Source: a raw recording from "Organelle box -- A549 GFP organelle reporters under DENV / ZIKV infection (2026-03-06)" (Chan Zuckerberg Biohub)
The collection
Live A549 human lung adenocarcinoma cells, each well carrying one GFP-tagged organelle marker, were imaged in 3D every 6 h on a spinning-disk confocal, in two uninfected wells, one dengue-infected well and one Zika-infected well. For this marker there are 9 dengue fields (C3), 9 Zika fields (D3) and 17 uninfected fields (A3, B3). Fields of one well may overlap and are not independent replicates.
This movie: one field of dengue well C3. Left, GFP-tagged VPS35, a marker for retromer / endosomes. Right, one plane of label-free phase reconstructed from brightfield. There are 4 frames, at 0, 6, 12 and 18 h after the first; filming began a few hours after virus was added, and the dose is not given. Scale 0.353 µm per pixel. No channel reports which cells are infected. The GFP is a maximum projection that may not span the whole cell depth, shown reduced in size with gamma 0.7; the brightest parts can saturate. Bleaching, drift and focus are not corrected, and cells can move, divide or detach unseen between frames. Nobody chose this field for what it shows, so it may be uneventful.

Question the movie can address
What do the VPS35-GFP signal and the cells' appearance in phase do over 18 h in a dengue-exposed well, and does this differ from the uninfected and Zika wells?

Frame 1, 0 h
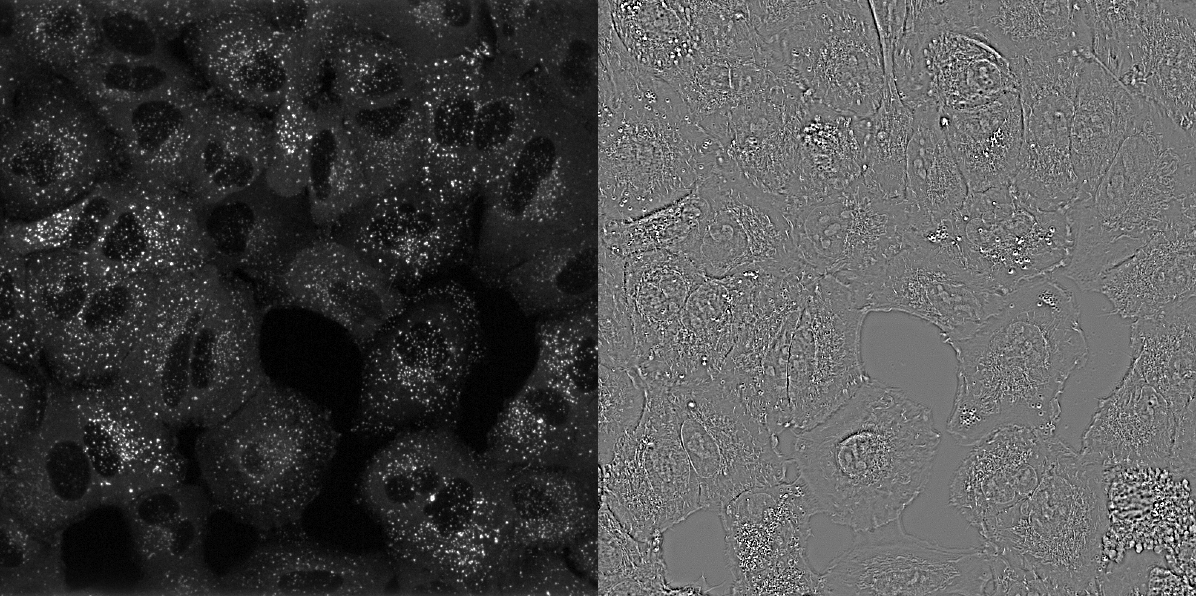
These A549 cells carry GFP on VPS35, the scaffold subunit of retromer. In general, retromer cycles between the cytosol and endosomes, where Rab7 and SNX3 help recruit it, and it rescues receptors from lysosomal degradation by sending them to the Golgi or back to the plasma membrane. The marker therefore reports both a soluble pool and the endosomes retromer has docked on. Dengue virus is known to enter by endocytosis, fuse from acidified endosomes and then replicate on ER membranes, so the experiment asks whether infection later changes the number, size or placement of retromer endosomes, or the cells' health.

A few hours after virus addition, retromer appears normally distributed. Most cells hold many separate VPS35 puncta, scattered to the cell margin but often denser beside the nucleus, over a dim cytosolic haze largely excluded from the nuclei. Brightness differs between neighbours, probably through expression level or cell thickness, and one large perinuclear spot stands out in a cell by the gap. The cells form a flat, nearly continuous sheet with a few bare gaps. A few contain coarse granules or vesicles in phase, and one at the edge is intensely granular, perhaps stressed. With no infection reporter, none of this can be assigned to dengue.

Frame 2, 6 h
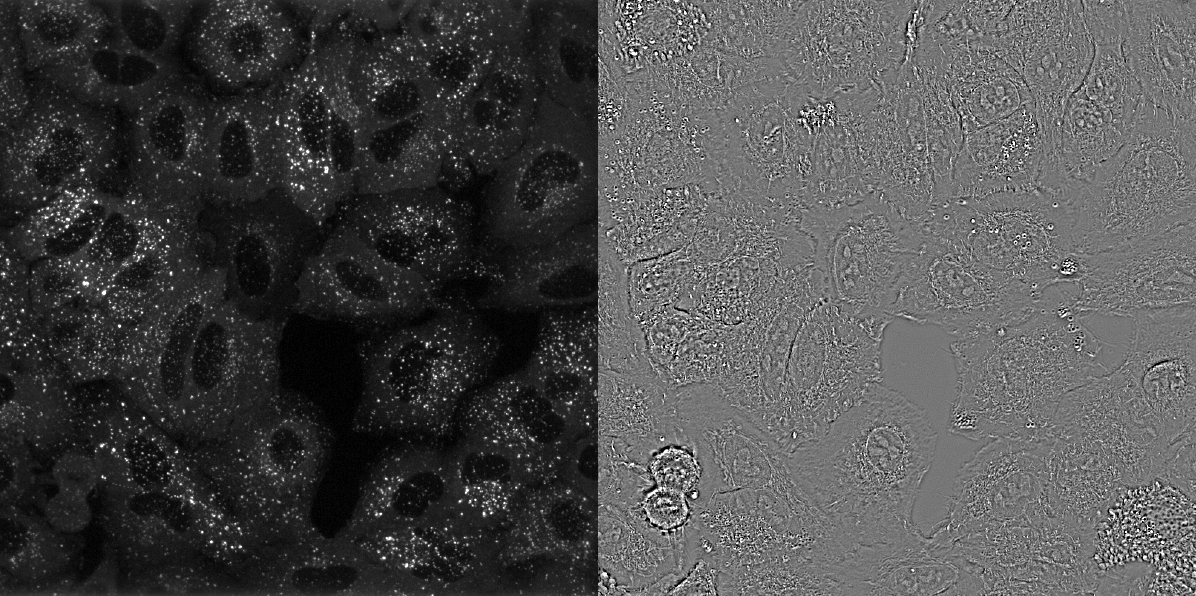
The sheet is spreading and closing its gaps while its retromer system looks much as it did. Bare area has fallen from about 9% to 5% of the field, unevenly: the spaces near the lower edge are largely covered and the gap on the right has shrunk to about a third, while the central gap has lost only about a fifth. Lamellipodial crawling is the probable cause, and the trend argues against widespread cell loss so far.

Most cells still hold discrete VPS35 puncta over a cytosolic haze, at nearly the same density per covered area, without general clumping or dispersal. In the cell right of the gap, the densest puncta have moved from below the nucleus to its far side. Endosomes may be following a shifted centrosome, since dynein generally gathers them there.

Two rounded cells now touch at lower left. Their VPS35 is diffuse, about as bright as their neighbours' haze, with few puncta and no nuclear shadow, which fits a cell finishing division, although dying cells can also round and their puncta may lie outside the projected depth. The intensely granular edge cell persists, and its granular outline encloses a nucleus and fine VPS35 puncta. Nothing here points specifically to dengue.

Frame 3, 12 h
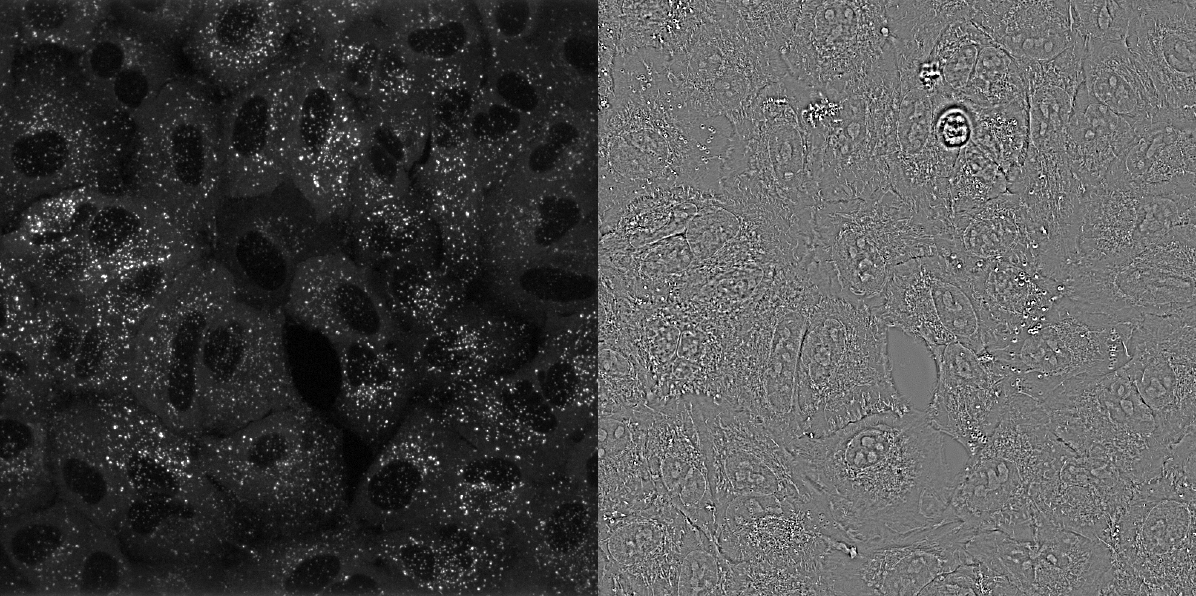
The sheet keeps filling in, and retromer stays on discrete endosomes. Cells around the central gap have made their largest advance yet, leaving a lens-shaped hole about 20 by 33 µm with a thin space below, well under half the bare area of 6 h. The territory of the single cell right of the gap now holds two smaller cells, each with a VPS35 cluster beside or over its nucleus. This probably reflects an unseen division, though a neighbour could have moved in.

The rounded pair at lower left is gone and flat cells occupy its place, which favours daughters respreading over dying cells, although detachment remains possible. The edge cell has lost its intense granularity, yet a nucleus and VPS35 puncta lie in almost the same place, now in a flat cell. It has probably flattened rather than died, as granular cells do in an uninfected field of this set. A small, refractile round body now sits over the upper sheet, possibly a dying cell or debris.

VPS35 clusters have shifted locally without a shared direction, suggesting ongoing endosome transport and cell movement. Neither widespread damage nor a field-wide retromer change is evident, but this does not rule out infection.

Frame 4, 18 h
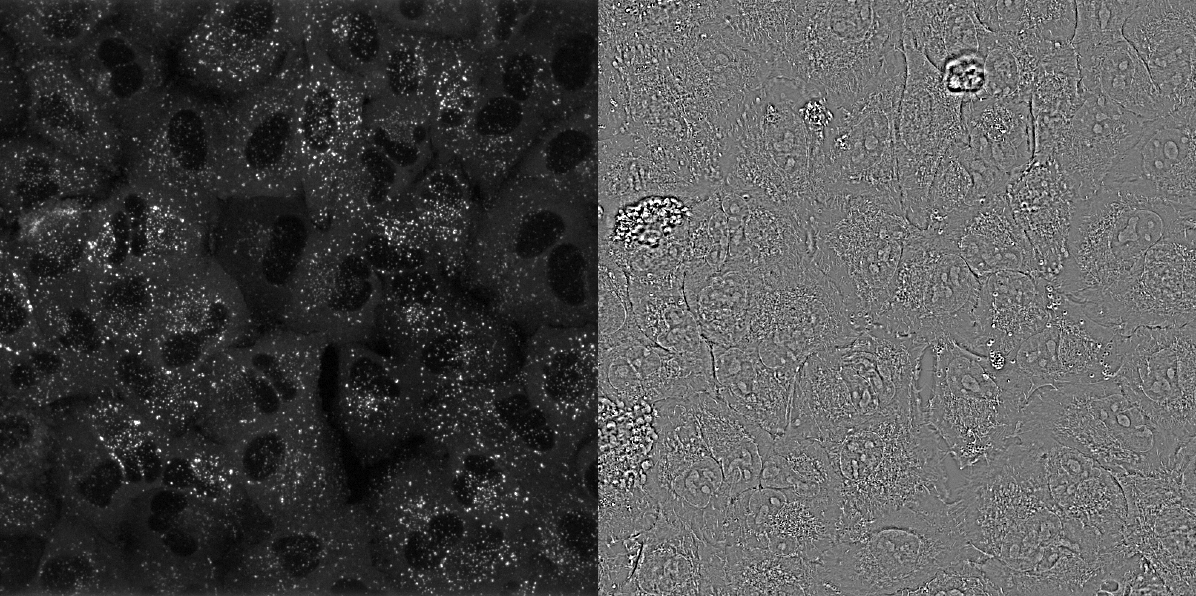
The sheet keeps crowding inward while retromer stays on discrete endosomes, even though at least one cell now looks ill. Cells have squeezed the central gap to a slit about 7 µm wide, though a poorly covered space persists below it. The cells right of the gap keep their VPS35 clusters on the same side of the nucleus, suggesting stable endosome positioning there. Close-paired or lobed nuclei are common, but they have been since 0 h; one touching pair in the upper left has stayed together throughout, probably in a binucleate cell.

At upper left, a body packed with coarse granules or vacuoles now lies where a cell bright with VPS35 puncta sat at 12 h. The signal there has become a blurred haze while puncta in the adjoining flat cell remain sharp, so that cell has probably rounded up out of focus and may be dying. The granular cell at the left edge differs: its nucleus lies where an ordinary cell's did at 12 h, so it has probably retracted and need not be dying. The refractile body above the upper sheet is displaced and irregular, or replaced.

Such changes could be viral or ordinary turnover, and no signal here tells them apart. Across the sheet, retromer shows no general redistribution over 18 h.

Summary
Retromer generally cycles between the cytosol and endosomes, sorting receptors away from lysosomes. In these A549 cells, VPS35-GFP shows both pools at 0 h: many separate puncta, often denser beside the nucleus, over a weak cytosolic haze. This arrangement persists to 18 h. Puncta stay at about 54-57 per 1,000 µm² of covered area and carry about a third of the signal throughout. Clusters shift within cells, probably through motor-driven endosome transport and movement of the cells themselves, but they neither collapse nor disperse across the field.

Meanwhile the sheet fills in. Bare area falls from about 9% to 1%, and the central gap becomes a lens-shaped hole by 12 h and a slit at 18 h. Nuclei rise from roughly 45 to roughly 60 by eye, and a rounded pair at 6 h gives way to flat cells at 12 h, so division probably contributes alongside crawling. Intensely granular cells at the margins keep their nuclei and VPS35 puncta, and one probably flattens again, so that texture need not mean death. The refractile bodies, and the coarsely granular cell with blurred VPS35 at upper left at 18 h, are better candidates for dying cells.

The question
In this dengue-exposed field, VPS35 stays punctate with no obvious change in number, brightness or placement, and phase shows spreading and crowding with a little local damage at 18 h. The haze is steady, so bleaching is not evident; computationally dimming puncta by a fifth would have lowered the count by about 15%.

The comparison, with a second dengue field, two uninfected and two Zika fields, finds no clear retromer difference. Punctum density over 18 h goes from 57 to 54 and 50 to 46 with dengue, 56 to 60 and 50 to 54 uninfected, and 51 to 53 and 43 to 42 with Zika. Differences between fields are as large as any change with time. Every sheet fills in, and clustering of puncta loosens slightly in all. These are few fields, not independent within a well, and the uninfected ones began much sparser (about a third bare). Infected cells cannot be identified, so few may have been infected, or dengue may leave retromer and cell shape largely intact this early. In another study, A549 cells all infected with dengue-2 looked no different from mock cells at 28 h (PMC3966871).

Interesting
1. Strongly refractile or coarse bodies may be accumulating late in dengue-exposed cells. The area of strongest phase contrast at 18 h is about 730 and 830 µm² in the two dengue fields, 540 and 150 in Zika and 100 and 50 in uninfected ones. It could mark early death, but the measure also catches living granular cells, and denser sheets may retain more debris. Confidence is low; all fields with death and viral antigen stains would test it.

2. Punctum density falls slightly (6-8%) in both dengue fields and rises about as much (7-8%) in both uninfected ones. Retromer could be leaving endosomes, but different crowding or focus explains it as well. Confidence is low; matched densities and replicate wells would test it.

3. One cell left of centre in the upper sheet, or its successor, keeps a VPS35 haze a third to a half of nearby cells' from 0 to 18 h. Stable differences in tagged VPS35 expression seem likelier than a progressive viral effect. Confidence is good for the dimness, low for the cause; total VPS35 and viral antigen staining would separate them.

4. The upper-left site is rich in VPS35 puncta from 0 to 12 h, before the granular cell appears at 18 h. Endosomal stress might precede death, but chance or a different cell is equally possible. Confidence is low; frequent imaging with lysosome, caspase and infection reporters would test it.

